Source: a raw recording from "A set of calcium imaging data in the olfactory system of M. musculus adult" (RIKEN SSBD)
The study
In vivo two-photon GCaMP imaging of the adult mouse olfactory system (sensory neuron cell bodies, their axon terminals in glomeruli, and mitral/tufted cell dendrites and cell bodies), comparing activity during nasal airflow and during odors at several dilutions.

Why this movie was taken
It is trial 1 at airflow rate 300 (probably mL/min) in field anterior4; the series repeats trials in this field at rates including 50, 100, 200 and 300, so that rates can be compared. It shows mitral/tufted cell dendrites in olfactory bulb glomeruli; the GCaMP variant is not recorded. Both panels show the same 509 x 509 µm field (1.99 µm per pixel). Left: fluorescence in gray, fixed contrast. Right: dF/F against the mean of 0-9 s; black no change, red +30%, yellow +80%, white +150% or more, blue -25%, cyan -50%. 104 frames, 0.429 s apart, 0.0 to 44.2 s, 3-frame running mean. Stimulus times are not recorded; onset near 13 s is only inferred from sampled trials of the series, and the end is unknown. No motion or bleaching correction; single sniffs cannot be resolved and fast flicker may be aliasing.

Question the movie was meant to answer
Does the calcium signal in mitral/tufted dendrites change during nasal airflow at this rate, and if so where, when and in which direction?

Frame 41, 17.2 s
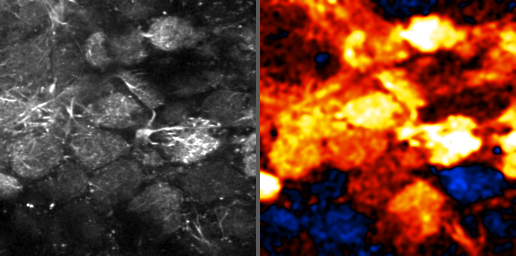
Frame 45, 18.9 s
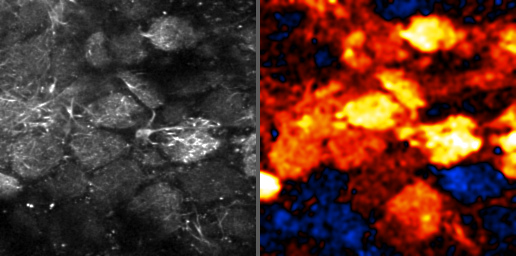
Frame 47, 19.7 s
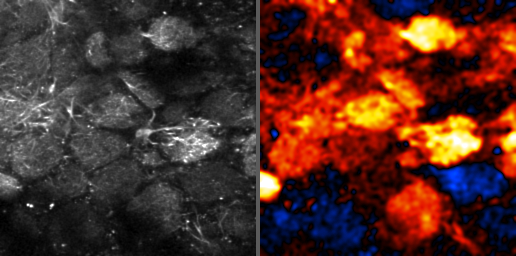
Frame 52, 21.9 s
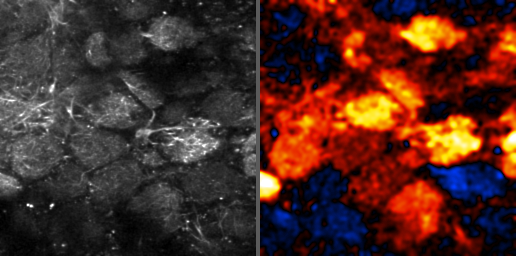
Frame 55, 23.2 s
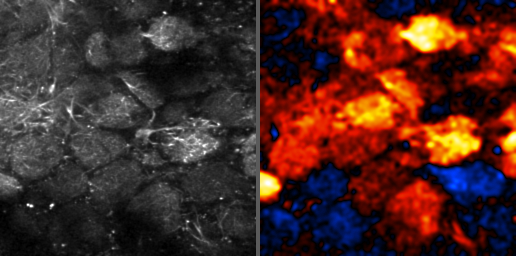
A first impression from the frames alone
Suppression turning into a long activation after airflow ends. Seen: both territories are below their mean from about 15 s, cross it at 25.3-25.7 s, reach about 20% above it and stay raised for more than 10 s. The notes report the same switch in three repeats, and that in a rate-50 trial one of them stays suppressed until about 24 s although excitation ended near 17-18 s. Inference: these glomeruli seem to follow the presence of airflow itself rather than inhibition from excited neighbours. A return of odor, carbon dioxide or humidity at the epithelium when flow stops could act as the real stimulus. Brief post-inhibitory rebound is a poor fit to an activation this long.

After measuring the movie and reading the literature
Glomerulus dimmed by airflow, overshooting when it stops
In the smell centre of one mouse's brain, one small processing unit dimmed for about ten seconds during presumed nasal airflow in all six trials examined, then became brighter than before for several seconds or longer, even in the two low-flow trials where most neighbours had already gone quiet.

Two things that would decide the question cannot be tested here: airflow duration is never varied, and no valve, breathing or sensory-terminal signal comes with the movies. Airflow end at about 23-24 s is inferred.

What is seen is solid. While most of the field brightens, one lower-left glomerulus (LL1) dims by about 19% in the main movie, crosses baseline at 25.2 s and peaks at +45%. Suppression followed by overshoot occurs in 6 of 6 trials at rates 50 to 300, fills the glomerulus and survives changes of baseline and subtraction of the surrounding ring. Its neighbour LL2 makes the full switch in only 4 of 6 trials, failing at 100 and 50. The overshoot's length is uncertain: 5 to 20 s depending on trial and baseline, because LL1 creeps up before onset.

The low-rate trials matter most. At 50 and 100 the excited glomeruli fall to half by 15-16 s, yet LL1 stays down and starts rising at 23.3-23.7 s, 2 of 2 trials; only 1 and 10 tiles are still raised above 20%, against 463-538 at rate 300. At 200-300, LL1 rises at 24.2-24.6 s as excitation collapses. Inhibition from the visible neighbours is therefore unlikely to be the sole cause for LL1, as the reader inferred. It may well contribute: raw suppression looked deepest at rate 50, but part of that is field-wide dimming, and ring-subtracted suppression tends to deepen with neighbour excitation (rho -0.77, p=0.07, n=6). One neighbour also decays slowly, and glomeruli outside the field are unseen. LL2 fits lateral inhibition about as well as anything.

The cause is untested. Reduced tonic sensory input during flow is the best-supported account: suppressed mitral/tufted calcium nearly always accompanied reduced glutamate in earlier work, which also linked glutamate drops to clean-air inhalation (PMC8059884). Odor or CO2 washout could do this, but predicts no overshoot by itself, and replacing room air with tank air changed basal activity little in awake mice (PMC13116878). Circuit inhibition with rebound remains open (PMC3578271). Another suppressed glomerulus in this field does not overshoot reliably, so no general class of airflow-OFF glomeruli is claimed.

The running mean spans about 1.3 s and cannot create a ten-second reversal; unsubtracted detector offset makes the percentages approximate. The likely source paper (Iwata et al. 2017) could not be opened and may plot these trials. Suppression by air and offset rebound are known kinds; what is added is one glomerulus, one field and presumably one animal, across a six-fold range of flow.

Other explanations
1. Lateral inhibition from excited glomeruli, then disinhibition (sole cause: about 15% for LL1, about 40% for LL2; as a contributor to LL1 more likely than not). For: at 200-300 the time courses mirror each other; ring-subtracted LL1 suppression tends to scale with excitation (p=0.07, n=6); LL2 is not held down at low rates. Against: 2 of 2 low-rate trials keep LL1 suppressed with neighbours near baseline. Out-of-field glomeruli are not excluded, and one bright neighbour about 90 um away was still +102% (100) and +35% (50) at 18.9-22.7 s.
2. Sustained intraglomerular, granule-cell or centrifugal inhibition during airflow plus network rebound (about 25%). For: rebound above baseline after odor-evoked inhibition in juxtaglomerular neurons (PMC3578271). Against: an overshoot of 5-20 s is long for intrinsic rebound; not excluded for circuits.
3. Direct mechanosensory OFF input (about 5%): timing only.
4. Artefact (about 5%). Drift, blur, the 3-frame running mean (about 1.3 s) and the 4 um display blur cannot make a 10 s reversing signal confined to a glomerulus. Field-wide dimming at rate 50 and the slow pre-onset rise do change the amplitudes, and detector offset makes percentages unreliable.
5. Fixed-delay rebound independent of airflow end: not excluded.

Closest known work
Nearest: PMC8059884 (opened, passages read): suppressive M/T calcium nearly always with suppressed glutamate; occasional inhalation-linked glutamate decreases attributed to clean air. Same: flow-linked suppression explained by input loss. Differs: odor or single inhalations; no flow-rate series and no long overshoot in the passages read. What is left as new: one glomerulus staying suppressed to the presumed airflow end at 50-300, including 2 trials with most in-field neighbours quiet, then overshooting.
PMC6597857 (opened, passages read): 21 of 231 superficial tufted and 2 of 89 mitral cells suppressed by clean-air inhalation; phasic, single cells.
PMC3578271 (opened, passages read): juxtaglomerular OFF cells tracking odor duration, and inhibited cells with rebound; odor, local neurons, duration varied.
PMC13116878 (opened, passages read): glomerulus-specific basal activity partly driven by airflow; plugging lowers it; ambient odor minor.
PMC11908152 (opened, passages read): M/T glomerular suppression grows with excitation; compatible with the ring-subtracted trend here.
PMC7335155 (opened, passages read): sensory-neuron antagonism, loosely related.
Iwata et al. 2017: not openable.

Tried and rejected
Rejected as sole causes of the LL1 switch: drift, heterogeneity within the region, spontaneous pre-stimulus steps, surround contamination. Withdrawn from my first draft: that LL1 suppression runs opposite to neighbour activity, because ring subtraction removes and tends to reverse this; and that the overshoot lasts at least 8 s, because it is 5.1 s in the strictest variant of the main movie. The claim that both glomeruli behave alike fails in 2 of 2 low-rate trials. The right-hand glomerulus (x~205, y~180) is suppressed in 6 of 6 but rebounds inconsistently and falls to -51% at rate 50 without recovery; counter-evidence to a general airflow-OFF class. Folder other2 was on disk without my opening it; I counted its files only and did not analyse it, to respect the five-movie limit.

